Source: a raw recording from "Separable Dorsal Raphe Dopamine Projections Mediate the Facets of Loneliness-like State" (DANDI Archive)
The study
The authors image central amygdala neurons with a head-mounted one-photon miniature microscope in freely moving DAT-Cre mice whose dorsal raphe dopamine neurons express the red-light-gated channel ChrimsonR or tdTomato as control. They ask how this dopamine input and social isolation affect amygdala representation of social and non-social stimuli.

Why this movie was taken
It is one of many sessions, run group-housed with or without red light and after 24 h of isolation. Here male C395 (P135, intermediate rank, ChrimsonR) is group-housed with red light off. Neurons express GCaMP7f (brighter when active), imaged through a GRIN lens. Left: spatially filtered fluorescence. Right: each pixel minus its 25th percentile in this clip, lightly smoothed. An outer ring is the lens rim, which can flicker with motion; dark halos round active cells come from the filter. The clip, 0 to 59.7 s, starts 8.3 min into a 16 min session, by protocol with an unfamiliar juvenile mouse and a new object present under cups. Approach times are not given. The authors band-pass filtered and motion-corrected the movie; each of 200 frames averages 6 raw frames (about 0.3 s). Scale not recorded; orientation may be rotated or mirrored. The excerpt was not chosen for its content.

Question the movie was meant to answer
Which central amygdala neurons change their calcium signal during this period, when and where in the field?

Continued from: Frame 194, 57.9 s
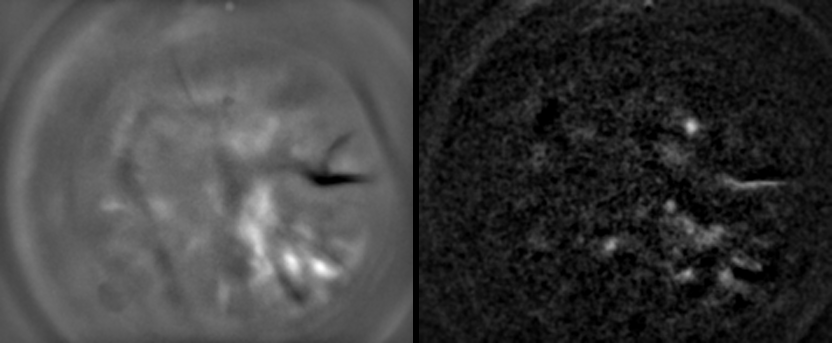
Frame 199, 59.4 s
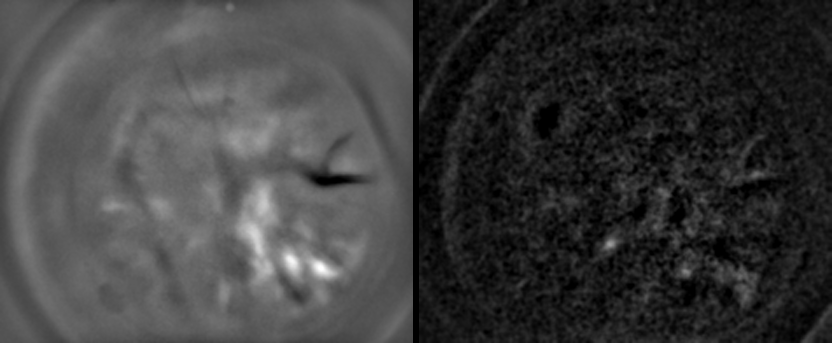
Two neurons are clearing calcium after separate bursts while the apparent joint activity around them collapses. The isolated cell between the bright group and the distant cells stays a compact spot as the vessel edge and broad patches vanish at 58.8 s. It is strongest around 58.5 to 58.8 s, then dims slowly, so a burst followed by calcium clearance, perhaps with some continued spiking, is well supported.

The cell across the vessel loses half of its signal within about a second and is faint by 58.8 s. It rose and fell in nearly the same way at 45.0 s, and the much larger shift at 51.3 s produced no such spot, so a brief burst remains the best explanation even though the tissue settles at the same time. Most of the bright group's signal, in contrast, falls in that single step and was largely displacement. Its lowest spot survives, then weakens by 59.4 s, which suggests modest real activity, while a diffuse patch beside it may be out-of-focus neurons or neurites.

The dark spot persists through both displaced and still moments, so the cell across the field remains at its lowest calcium level of the clip, probably not firing or firing little.

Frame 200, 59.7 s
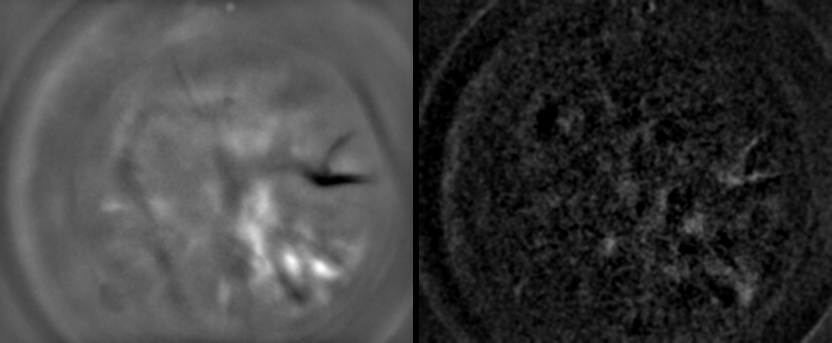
The population ends the clip with little confirmed activity, as one neuron's calcium falls and the tissue shifts again. The isolated cell between the bright group and the distant cells dims and loses its sharp centre, which fits continuing calcium clearance after its burst, although the shift may blur it too. The lowest spot in the bright group breaks into haze, so any activity there is now weak.

A diffuse patch appears on the group's vessel-facing flank, but it has a dark area beneath it, and the vessel edges and rim strengthen in the same 0.3 s step. Displacement is therefore more likely than a new transient, and no later frame can test this.

The dark spot persists but narrows as a faint bright patch appears beside it. Movement probably reshapes it, while the cell itself remains near its resting calcium. Why it fell silent, and any link to the juvenile, object or natural dopamine release, remain unknown.

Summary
Central amygdala neurons are mostly inhibitory and inhibit one another [PMC12240933], so which cells fire together helps shape output. GCaMP7f reports their spiking indirectly, through calcium entry and slower clearance.

In this minute, individual neurons fired in staggered, partly overlapping episodes, and several fired repeatedly. About four transients were already decaying at 0 s. The cell across the field fired five times, peaking near 8, 13, 26, 35 and 46 s. From 18.3 s, cells in the bright group joined, including two neighbours at its upper end, and overlap was broad near 23 s. The vessel-side neuron and a cell near the rim rose together at 33 s. At 42.3 to 42.6 s, spots in the bright group rose together, and through 47 s they overlapped with the cell across the field and a second distant neuron. A cell across the vessel fired briefly at 45.0 and 57.6 s, and an isolated cell fired at 39.0, 41.7 and 58.5 s.

Repeated brain shifts, strongest around 13 to 15.6 s, 21.9 to 22.8 s, 43 to 49 s and 51 to 53.4 s, added bands and edges that collapsed when the tissue settled.

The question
The movie answers this for isolated cells and partly for the bright group. The best-supported changes occur in the cell across the field (five transients); the vessel-side neuron (0 and 33 s); the cell across the vessel (45.0 and 57.6 s); the isolated cell (39.0, 41.7 and 58.5 s); the second distant cell (peak about 47 s); two upper cells of the bright group, one cell diameter apart (peaks about 20.4 and 22.2 s); a lower-edge cell (from 18.3 s) and its neighbour (8.4, 28.8 and 36 s); and two rim-side cells of the bright group (one at 33 and 42.6 s, the other at 42.6 s). A patch near the lens rim (6.5 and 39.6 s) and a rim spot at 23.1 s are likely. Crowding and displacement prevent an exact cell count in the bright group, and no change can be linked to the juvenile, object or dopamine.

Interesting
First, the cell across the field is dark against its own baseline at 0 to 5 s, 18.6 to 21 s and from about 56.7 s, yet remains brighter than its surroundings. It was active for most of the minute, so the baseline lies above its resting level, and between several transients its signal did not return to rest. It may keep firing at a low rate between bursts. Confidence is high that the dark spot is this cell near rest, but low that it fires tonically. Electrophysiology during imaging could test this.

Second, decay differed between cells. The cell across the field took over four seconds to lose half its signal, many others two to three seconds, but the cell across the vessel only 0.6 to 1 s. The same indicator can therefore report faster decline here, so the slow cells probably kept spiking or cleared calcium more slowly. Confidence is moderate for the difference and low for its cause. Recording spikes with imaging would separate the two.

Third, some onsets nearly coincided, at 33 s and at 42.3 to 42.6 s, while the tissue moved little. Shared input or arousal before movement could recruit these cells, but two coincidences in one minute may be chance, so confidence is low. Longer recordings with behavioural video and head accelerometry would test it.

